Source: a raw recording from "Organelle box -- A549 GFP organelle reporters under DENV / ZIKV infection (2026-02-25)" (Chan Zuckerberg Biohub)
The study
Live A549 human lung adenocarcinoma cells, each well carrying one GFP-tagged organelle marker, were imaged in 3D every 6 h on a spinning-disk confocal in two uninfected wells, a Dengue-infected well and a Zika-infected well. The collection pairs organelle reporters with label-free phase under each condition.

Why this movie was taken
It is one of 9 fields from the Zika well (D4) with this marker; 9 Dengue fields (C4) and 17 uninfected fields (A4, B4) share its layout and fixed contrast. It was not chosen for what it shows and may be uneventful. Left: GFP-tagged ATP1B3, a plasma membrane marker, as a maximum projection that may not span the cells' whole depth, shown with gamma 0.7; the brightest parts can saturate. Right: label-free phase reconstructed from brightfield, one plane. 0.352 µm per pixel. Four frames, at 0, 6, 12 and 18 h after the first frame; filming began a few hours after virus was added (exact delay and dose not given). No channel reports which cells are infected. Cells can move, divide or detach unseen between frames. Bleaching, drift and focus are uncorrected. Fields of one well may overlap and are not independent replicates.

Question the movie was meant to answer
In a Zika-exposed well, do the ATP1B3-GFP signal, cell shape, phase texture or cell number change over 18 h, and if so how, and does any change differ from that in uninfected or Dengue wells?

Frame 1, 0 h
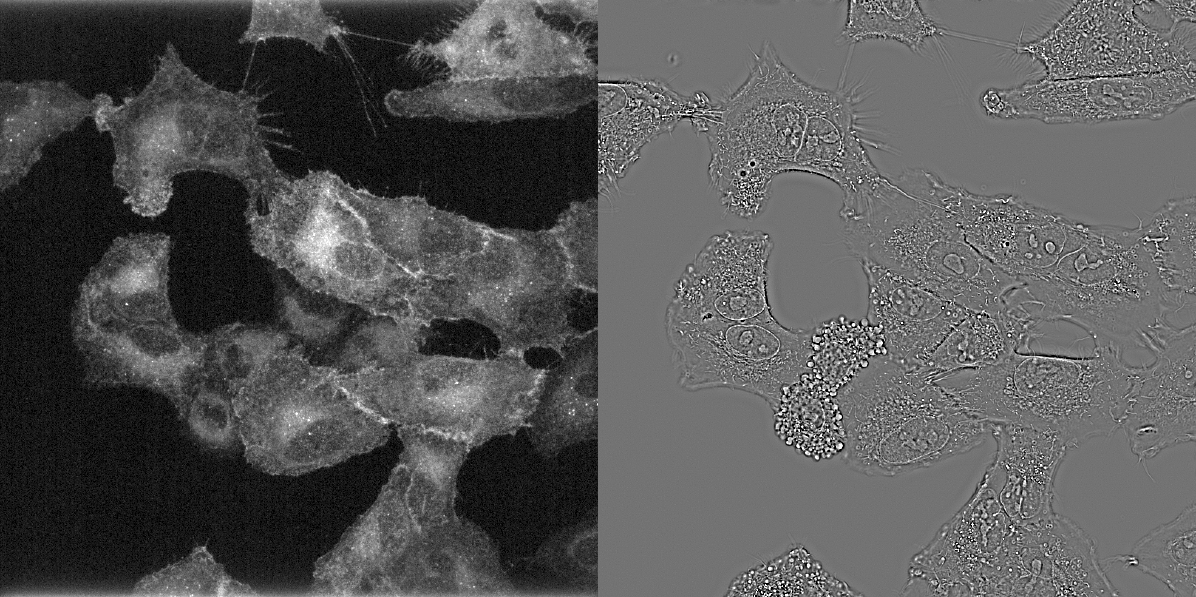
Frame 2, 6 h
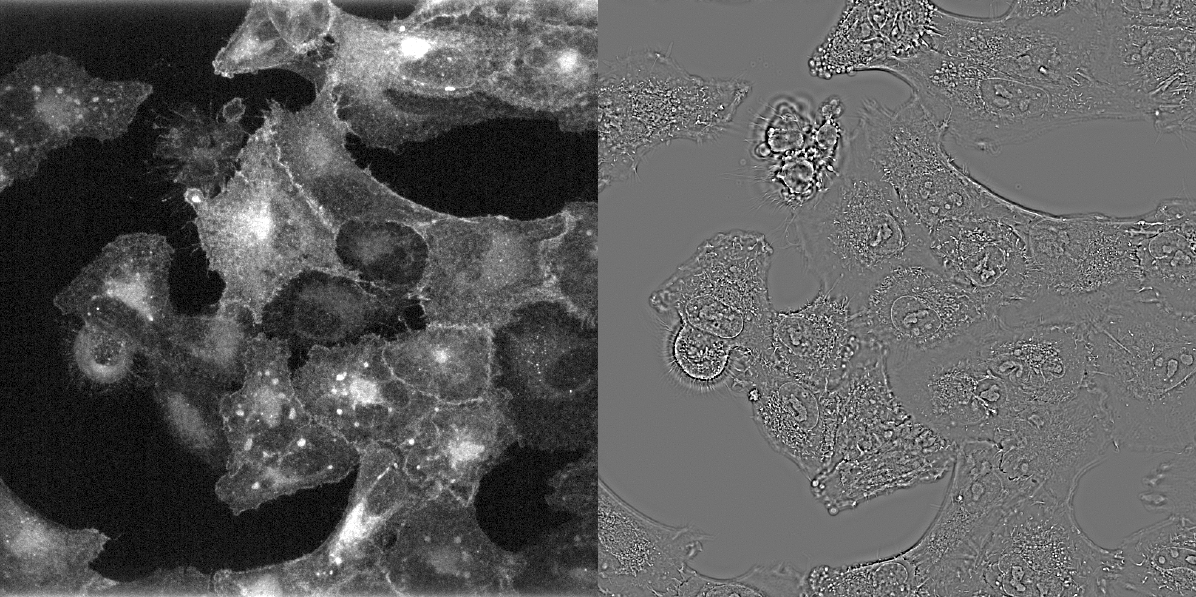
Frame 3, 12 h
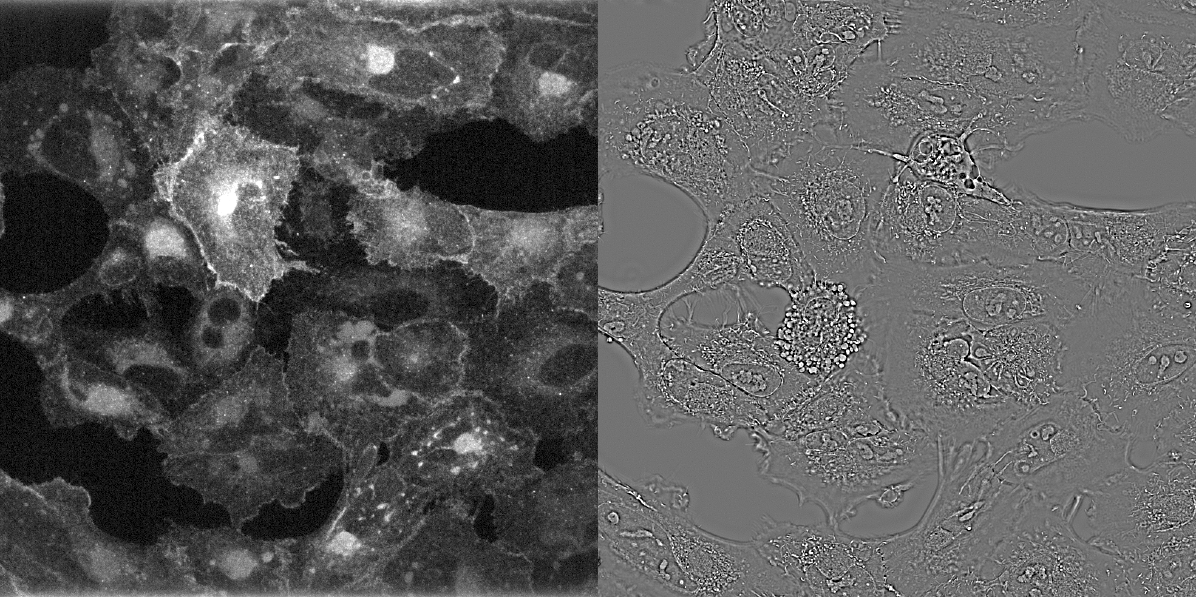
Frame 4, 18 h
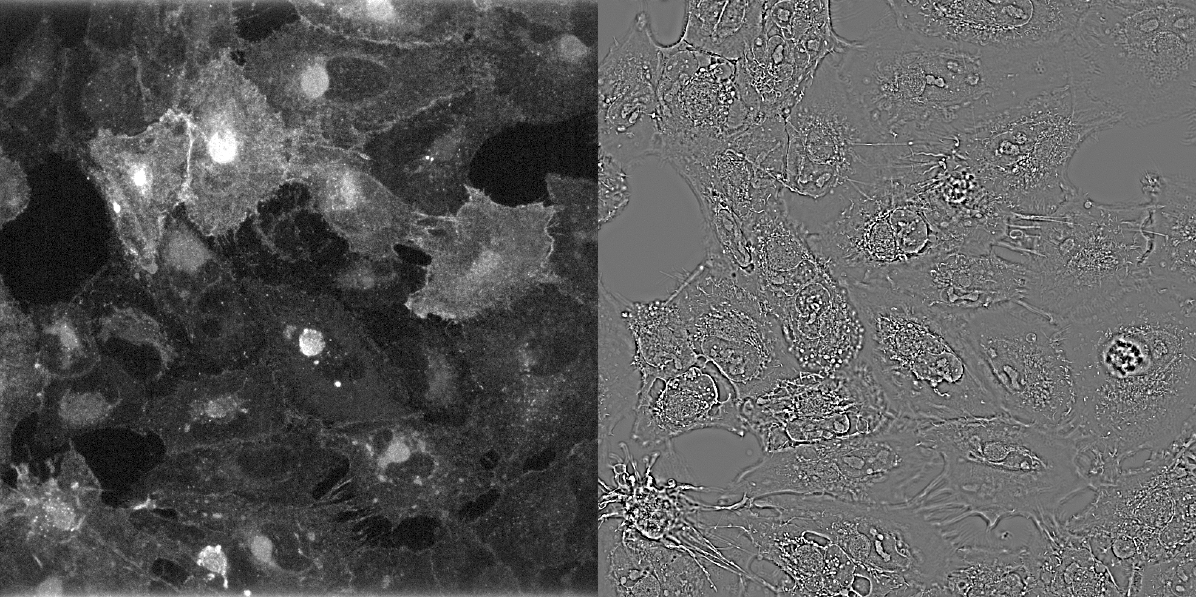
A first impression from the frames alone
Surface and contact ATP1B3 fades in most cells while internal masses persist. By 18 h most cells are dim with faint contacts, yet compact internal masses remain conspicuous and a few neighbours keep bright ruffles. Median signal over cells fell by about 30% from 0 to 18 h here and by nearly half in a second Zika field, but rose in three uninfected fields. Because bright and dim cells lie in the same illumination, uniform bleaching does not explain the pattern easily. Held-up delivery, lower synthesis or faster degradation of the pump would fit. Loss of surface pump could alter cell Na⁺ and volume, which is untested here. Replacement by low-expressing cells is also possible.

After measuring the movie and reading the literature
Pump marker dims in Zika and Dengue wells
In lung cells in one Zika well, a fluorescent subunit of the sodium pump dimmed by 40–51% over 18 hours in 3 of 3 fields measured, and by about 30% in 2 of 2 Dengue fields, while none of 3 uninfected fields dimmed; whether infection caused it, and whether the natural pump is lost, was not tested.

Three things could not be tested and limit everything below: which cells are infected, whether native surface pump falls, and what the internal bodies are.

The sodium pump's beta-3 subunit, tagged with GFP, marks the surface of these A549 cells. The first reader saw it fade while bright bodies remained inside. The fading is real. With gamma undone, the median over cells fell 40–51% in 3 of 3 Zika fields over 18 h and 29–30% in 2 of 2 Dengue fields, and in 0 of 3 uninfected fields from two wells. A cell mask drawn from phase alone agrees. The change is not specific to Zika, and each virus has one well.

Thin areas lost 42–54% in Zika, 33–38% in Dengue and at most 12% in uninfected fields; contacts weakened in 5 of 5 virus fields. Redistribution is less secure. The brightest interior held in 2 of 3 Zika fields, fell 42% in the third, and fell 8% and 26% in Dengue. Contacts fell relative to interior by 35–54% in Zika, but Dengue (16–20%) overlaps an uninfected field (20%). Compact bodies rose two- to elevenfold in Zika and two- to threefold in Dengue, against 1.4–1.5-fold in uninfected fields, but an earlier edge-contaminated counter showed little Zika rise, and one uninfected field reached Dengue levels at 12 h.

Bleaching is unlikely because uninfected fields do not fade. Spreading dilutes signal: one Zika pair dimmed yet kept its summed signal, and the main field's summed signal rose 20% as cells filled it. Covered area grew similarly in uninfected fields, however, where summed signal rose by over half. An isolated Dengue-well island lost 30% of its summed signal, although another dim cell joined.

Could processing have made it? Fixed contrast and gamma were common to all wells, and saturation was at most 0.3% of pixels. The maximum projection favours bright bodies over membrane and may miss depth, so it could exaggerate interior over surface; it should not by itself make only virus wells fade unless their cells sat differently in the stack.

The most economical cause is reduced supply: Dengue and Zika repress host translation, Dengue also in A549 (PMC5225315), the nearest paper I opened. ER retention of this pump's beta subunit is known in alveolar cells under high CO2 (PMC7073107). Faster degradation fits as well. What is left as new is the timed loss of ATP1B3-GFP in these wells. No paper accompanies the record, and ten searches found no report of it. An infection stain, surface biotinylation, an ER/Golgi marker and replicate wells would decide.

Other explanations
Well-to-well difference (plating, medium, position): about 15%. Starting levels overlap and two virus wells agree, but n is one well each.
Uniform bleaching: about 5%. Uninfected fields do not fade, assuming equal light dose. 
Focus, stack depth or projection: about 10%. Filopodia, ruffles and vesicles stay sharp, but a stack missing part of the cell could lose contacts; not testable without z data.
Spreading and dilution: contributes, not enough alone. Covered area rose 42–65% in uninfected and 30–58% in Zika fields, yet summed signal rose 53–77% in uninfected and changed +20, -14, -37% in Zika, -11 and -6% in Dengue. In the ZIKV_0 pair area rose 40% and summed signal did not fall, so dilution can explain that pair.
Replacement by dim cells or death of bright ones: about 15% as main cause. Dying cells are visible. An isolated DENV_0 island lost 30% summed and 47% median signal although a further dim cell joined.
Selective endocytosis or degradation: about 25% as mechanism; not separable from lower synthesis.
Tag or promoter effect: GFP copy may not follow native protein; untested.

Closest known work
Nearest: PMC5225315 (opened, passages): DENV and ZIKV repress host translation, DENV also in A549. Same viruses and cell line; no surface protein or Na,K-ATPase in the passages read. Left as new: the live, timed dimming of ATP1B3-GFP in Zika and Dengue wells and the internal bodies in Zika fields.
PMC7073107 (opened): high CO2 causes ER retention of Na,K-ATPase beta and lowers surface pump in alveolar cells including A549. Same process proposed; no virus.
PMC8648732 (opened): DENV/ZIKV Golgi stress and expansion. Golgi marker and other cell lines; no plasma-membrane protein.
PMC7363852 (opened): Na,K-ATPase inhibitors block ZIKV. Same virus and pump; no ATP1B3 hit, and pump loss after infection not examined in what I read.
PMC6829373 (opened): Zika placentas lose claudin-4 but keep E-cadherin. Other tissue and proteins; surface loss need not be general.
PMC8888635 and PMC11274427 (abstracts only): junction proteins lost in H5N1; membrane Na,K-ATPase lowered by H. pylori.

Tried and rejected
A loose grey-level mask took in edge glow and gave a false low at time 0; replaced by stricter GFP and phase masks. A first body counter marked cell edges, rose only slightly in Zika (3.7→4.2, 3.9→4.1, 2.7→3.7), and gave 8.9→3.1 in un2_1; an interior-only counter replaced it, so the body count depends on method. A raw ridge score fell only 7, 14 and 43% in Zika, 12 and 14% in Dengue (uninfected +16, +4, -1%), and includes body edges; an elongated-contact measure replaced it. A check failed on an array size and was rerun as; checks (viewing two pre-decoded folders) failed, but a check and 17 pictures show them. Whole-layer tracking was not attempted because 6 h gaps make identity unsafe. 'Bright neighbours rule out uniform fading' holds in the main field but hardly in the other two Zika fields; the uninfected wells are the better control.

